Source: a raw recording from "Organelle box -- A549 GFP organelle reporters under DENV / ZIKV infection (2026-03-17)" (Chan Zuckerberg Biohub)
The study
Live A549 human lung adenocarcinoma cells, each well carrying one GFP-tagged organelle marker (NPM1, H2BC21, ACTB, SLC3A2 or G3BP1), were imaged in 3D every 6 h on a spinning-disk confocal, with dengue virus, with Zika virus, or uninfected (two wells). The collection lets each marker be compared across these conditions.

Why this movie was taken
It is one of 9 ACTB fields from the dengue well C3, not chosen for what it shows, so it may be uneventful. Left: GFP-tagged ACTB, the actin cytoskeleton marker, as a maximum projection that may not span the cells' whole depth; gamma 0.7, fixed contrast, brightest parts can saturate. Right: label-free phase of the same field, one plane, reconstructed from brightfield. There are 5 frames, at 0, 6, 12, 18 and 24 h after the first; 0.353 µm per pixel. Filming began a few hours after virus was added; the exact delay and dose are not given. No channel reports which cells are infected. Cells can move, divide or detach unseen between frames. Bleaching, drift and focus were not corrected.

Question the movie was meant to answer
Do the GFP-actin signal, cell shape and cell number change over 24 h in a dengue-exposed well, and does any change differ from uninfected wells?

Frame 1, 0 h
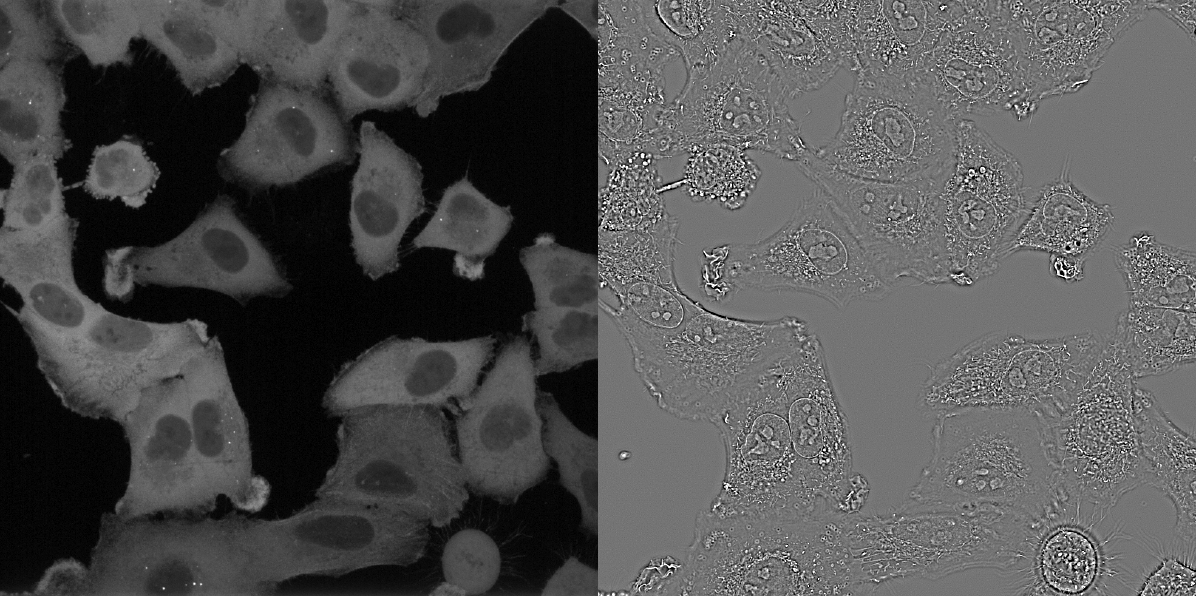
These A549 cells, epithelial cells from a human lung tumour, use β-actin to push out their edges, hold their shape, grip the substrate and round up for division. Actin cycles between soluble monomers and filaments, and GFP-ACTB reports both pools. The haze filling most cytoplasm is therefore probably largely unassembled actin plus fine unresolved filaments, while nuclei look darker, consistent with the active export of actin known from other work.

Dengue virus enters by endocytosis and replicates on ER membranes over many hours. The experiment asks whether that disturbs actin, shape or survival. A few hours after exposure, infected cells may still be in early stages, and nothing here identifies them.

At this point the culture looks mostly healthy: spread cells form loose islands around open space, with intact nuclei and nucleoli in phase. Actin concentrates in folded ruffles at a few cell tips, where membrane is probably lifting or retracting. One round cell is almost certainly in mitosis, probably metaphase: it has no interphase nucleus, and a narrow band across its middle excludes GFP-ACTB, as aligned chromosomes would. Radiating retraction fibres still tether it to its former footprint. A smaller, knobbly cell joined to a neighbour by a thin strand could be finishing division or be stressed. Phase also shows two spread cells with almost no GFP, one in the central cluster and one just above the knobbly cell, so expression is uneven and cells must be counted in phase.

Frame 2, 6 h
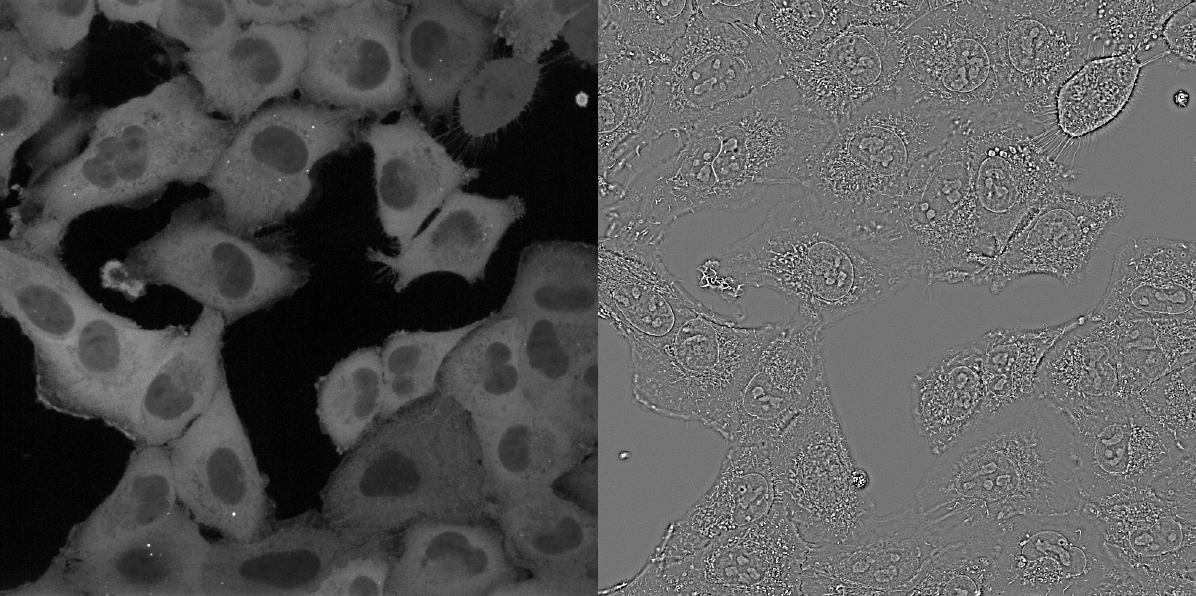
The cells are still spreading and dividing, with no clear sign of virus-induced damage. The mitotic cell of the first frame is gone and flattened cells occupy its area, consistent with mitotic exit and respreading. Nearby, two small adjoining cells now sit where one oval cell lay, probably its daughters. A weakly GFP-positive cell beside the upper open space has rounded into an oval held by retraction fibres. It too is probably in mitosis rather than detaching: phase shows no nuclear outline, and actin is excluded from two small patches about 8 µm apart, perhaps separating chromosomes.

The central cell now touches the lower-left island and has thin, finely fibred margins, as expected if actin assembly pushes lamellae into open space. Its folded, actin-rich tip has shrunk in place, probably as an old attachment is abandoned. The knobbly cell and its strand-linked neighbour are no longer recognisable. A large spread cell lies there instead, with two lobed nuclei pressed together and no visible boundary between them, so it is probably binucleate; whether it came from one or both of those cells is unclear. Cytoplasmic GFP-ACTB is broadly unchanged, and phase still shows the GFP-poor central cell, so that gap in signal is not open space.

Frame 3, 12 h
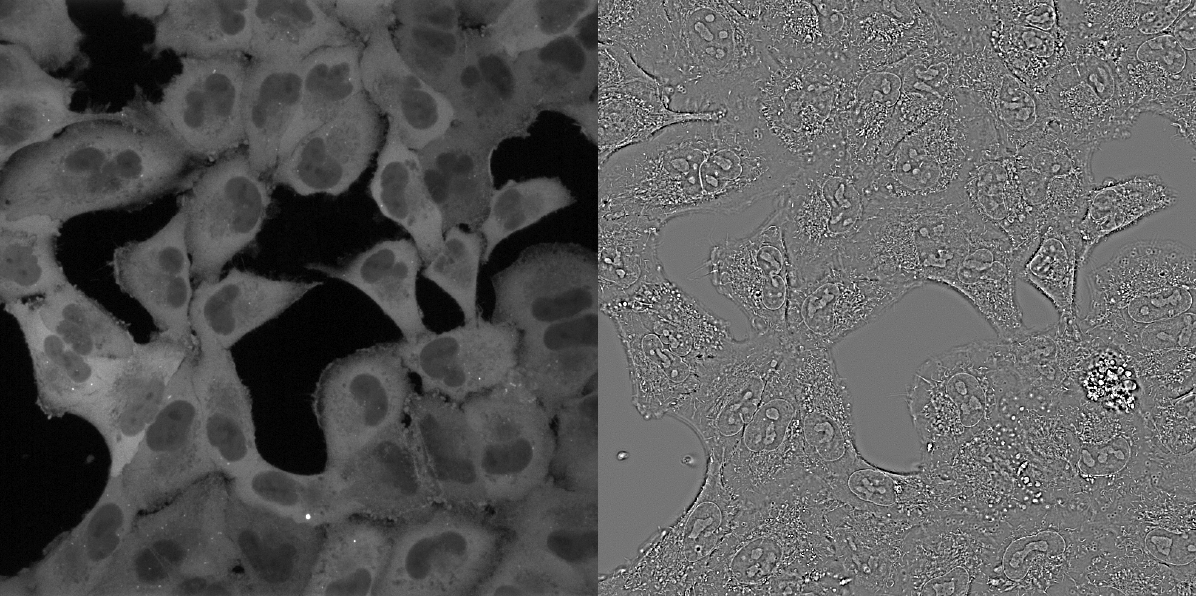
The population is still dividing and migrating, and the first possible cell death appears. Two smaller cells now lie side by side where the central cell was, probably its daughters, although a neighbour could have moved in. The large dim cell of the lower-right island has probably divided too: two dim nuclei now share its former footprint, with beaded actin lining a fresh seam between them. Vesicles bright in phase cluster along that seam and could be division remnants, stress or shed debris. The rounded cell beside the upper gap is gone and weakly GFP-positive spread cells occupy its area, consistent with completed mitosis. Spreading has joined the lower-left and lower-right islands. Smooth concave edges around the remaining gap suggest cortical actomyosin under tension between adhesions, and the old actin-rich tip has disappeared.

Phase shows the GFP-poor cell still filling the space between two tapering GFP-positive cells, so their tips border a neighbour rather than open ground.

In the lower-right island, a compact, vesicle-packed body about 19 µm across has appeared in phase, probably a dying cell or its remains. It adds no distinct GFP-ACTB signal, so it was GFP-poor or lies outside the projected depth. Dengue is possible, but uninfected cultures also lose cells. Elsewhere cytoplasmic GFP-ACTB is broadly unchanged.

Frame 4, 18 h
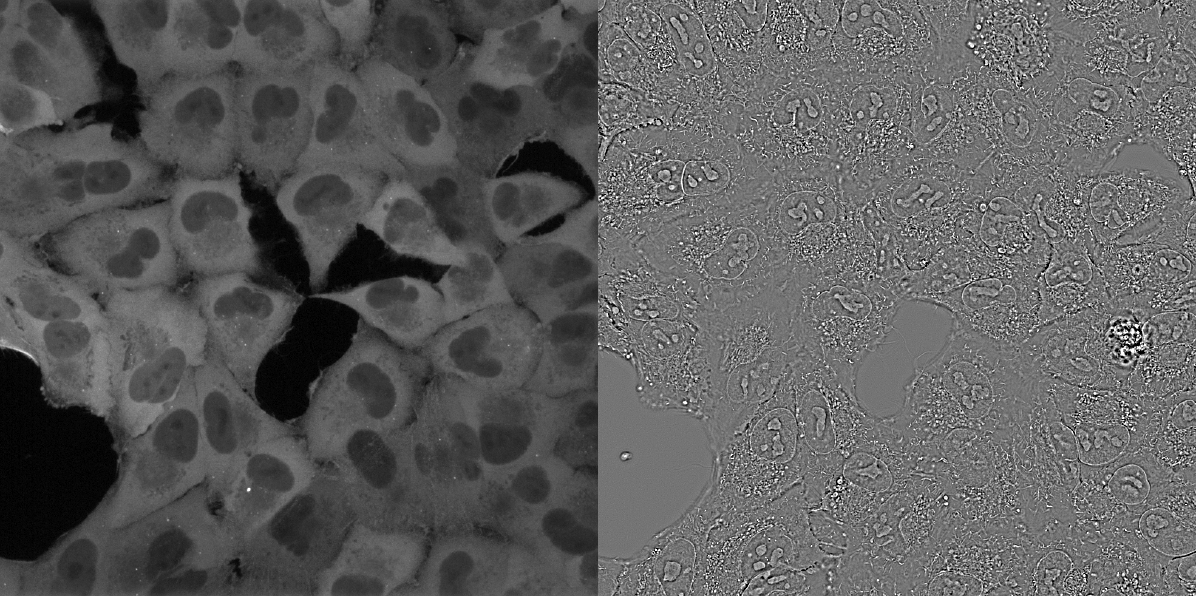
The culture is closing its open ground, with no visible sign of progressive virus damage. The two probable daughters of the central cell have separated and enlarged: one has spread into the gap beside it, erasing it, while the other has advanced into the central space. With neighbours pressing in from the other sides, only a smooth-edged hole is left there, probably through lamellar spreading and actomyosin tension. Of the three GFP-dark areas around the point where cell tips converge, phase shows two still occupied by GFP-poor cytoplasm, now with nucleoli in each, so the single GFP-poor cell has probably divided; only the hole below is bare.

The suspected dying cell has shrunk from about 19 to 16 µm and still shows no distinct GFP-ACTB, while the nearby vesicles and beaded actin seam have largely gone, so damage has not spread visibly. Several nuclei curve around granular cytoplasm. Flavivirus replication can gather ER beside the nucleus [PMC10754076], but such nuclei were present earlier and also fill uninfected A549 fields. Cytoplasmic GFP looks slightly more even, perhaps from spreading or bleaching.

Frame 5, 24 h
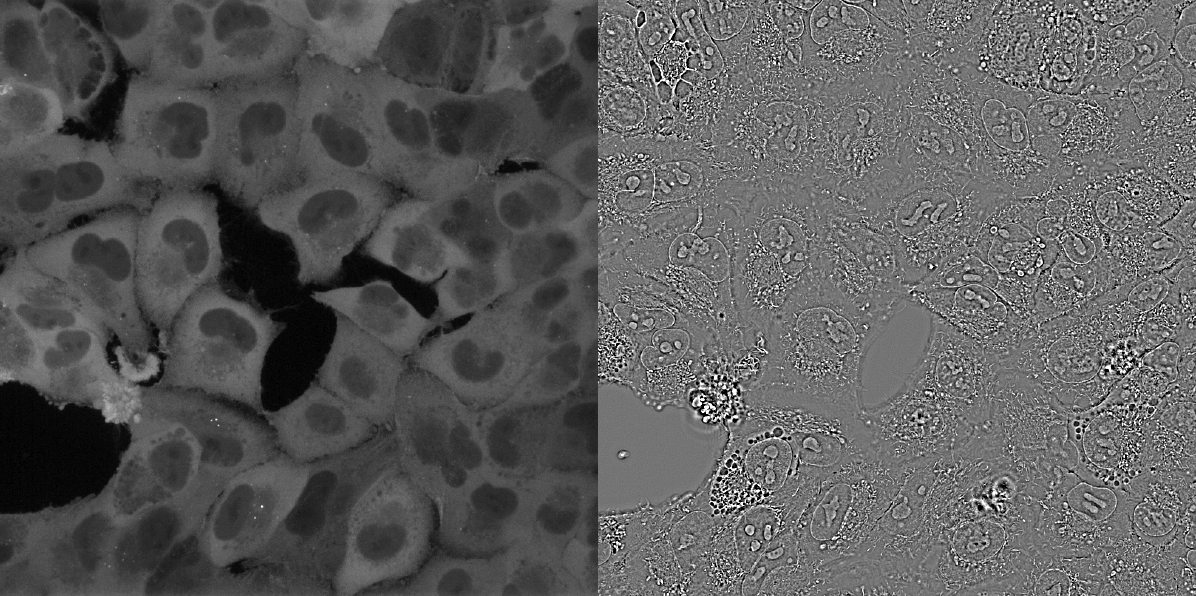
The sheet keeps closing its gaps, but cell stress and probable death are now clearer. Beside the left-hand gap, a compact, knobbly, GFP-ACTB-rich body about 15 µm across, dense in phase, sits near where a bright spread cell lay at 18 h. That cell's nucleus is no longer visible although its neighbours are still recognisable, so it has probably contracted and blebbed as actomyosin pulled its cortex away from the membrane. Next to the body, one of the probable daughter cells ends in a folded, actin-rich ruffle like those on free tips at 0 h, perhaps retracting or probing the vacated ground.

At least three cells now hold clusters of round vacuoles that exclude GFP-ACTB, from about 2 µm to 5 µm or more, around the nucleus. They look darker than cytoplasm in phase, as fluid-filled compartments would. Swollen endosomes, macropinosomes or ER could produce these. Similar cells appear at this time in two other fields of the dengue well and not in three uninfected fields, which makes an effect of infection more plausible without proving it. The older remnant persists, smaller still at about 14 µm, and another dense one has appeared nearby in the lower-right part of the sheet.

Most cells remain spread, the central hole has narrowed, and cytoplasmic GFP-ACTB is broadly unchanged. The 18 h picture of contained damage therefore no longer holds, but only one dengue well was examined and no marker shows which cells are infected.

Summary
A549 cells use β-actin to push out lamellae, grip the substrate and round up for mitosis; GFP-ACTB reports both soluble and filamentous actin. At 0 h the cells formed loose islands, with actin-rich folded ruffles at a few free tips and one rounded cell, probably in metaphase, held by retraction fibres. By 6 h that cell was replaced by flattened cells and another had rounded, without a nuclear outline, which in turn gave way to spread cells by 12 h, as mitosis would. Spreading, several probable divisions (including a large dim cell by 12 h and a GFP-poor cell by 18 h) and perhaps immigration merged the islands. By 18 h most open ground was covered and free-edge ruffles were scarcer, leaving smooth-edged holes probably shaped by actomyosin tension. GFP-poor cells filled some apparent gaps.

Early damage stayed local: a probable dying cell at 12 h became a remnant that shrank from about 19 to 14 µm by 24 h. At 24 h an actin-rich, knobbly body, another dense remnant and several vacuolated cells appeared, while most of the sheet stayed spread.

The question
Partly. Cell number clearly rises: visible nuclei roughly double by eye between 0 and 24 h, although migration into the field contributes. Shape changes from separate, tapering cells to a packed sheet. The share of the field without GFP falls from 46% to 11%, which overstates open ground because GFP-poor cells count as dark. Three uninfected fields fill in alike (46–56% falling to 7–19%), so growth and spreading show no clear dengue effect. The typical GFP-ACTB level within cells stays within about 6% of its start here, and drifts by roughly 2–11% in uninfected fields, so there is no bulk change beyond what bleaching, focus or spreading could give. Bright peripheral ruffles become fewer as free edges close, then actin brightens locally at the collapsed cell and the ruffle beside it at 24 h.

The one difference seen is vacuolation: at 24 h this field and two others from the dengue well contain cells ringed by GFP-excluding vacuoles, and no comparable cells are seen in three uninfected fields. This is suggestive only, because the fields come from one dengue well, may overlap, differ in focus, and carry no infection marker.

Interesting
1. Vacuoles cluster around nuclei in at least three cells at 24 h. They could be swollen ER, endosomes or macropinosomes, from infection or general stress. The related Zika virus causes paraptosis-like vacuolation with ER changes in human myoblasts [PMC7508361]. Their presence is fairly certain and their absence from three uninfected fields favours infection; their cause is still open. Test with ER and endosome markers, dextran uptake and viral-antigen staining, counting blind across replicate wells.

2. Indented, kidney-shaped nuclei seem commoner from 12 h than at 0 h, often curving around granular cytoplasm, but uninfected fields hold many too. Crowding or the centrosome and Golgi could therefore bend them without any virus, although flaviviruses also concentrate ER beside the nucleus [PMC10754076]. The trend here is an impression by eye. Test by measuring nuclear shape against density in infected and control wells, with dsRNA or NS3, lamin and centrosome stains.

3. At 24 h a curved, actin-rich fold borders the collapsed body beside the left-hand gap. It could be a retracting edge, a ruffle exploring vacated ground, or a neighbour beginning to engulf the body. Similar folds on free tips at 0 h make the first two likelier; engulfment is only a guess. Test with imaging every few minutes in 3D, a neighbour-membrane label, annexin V and Rac inhibition.

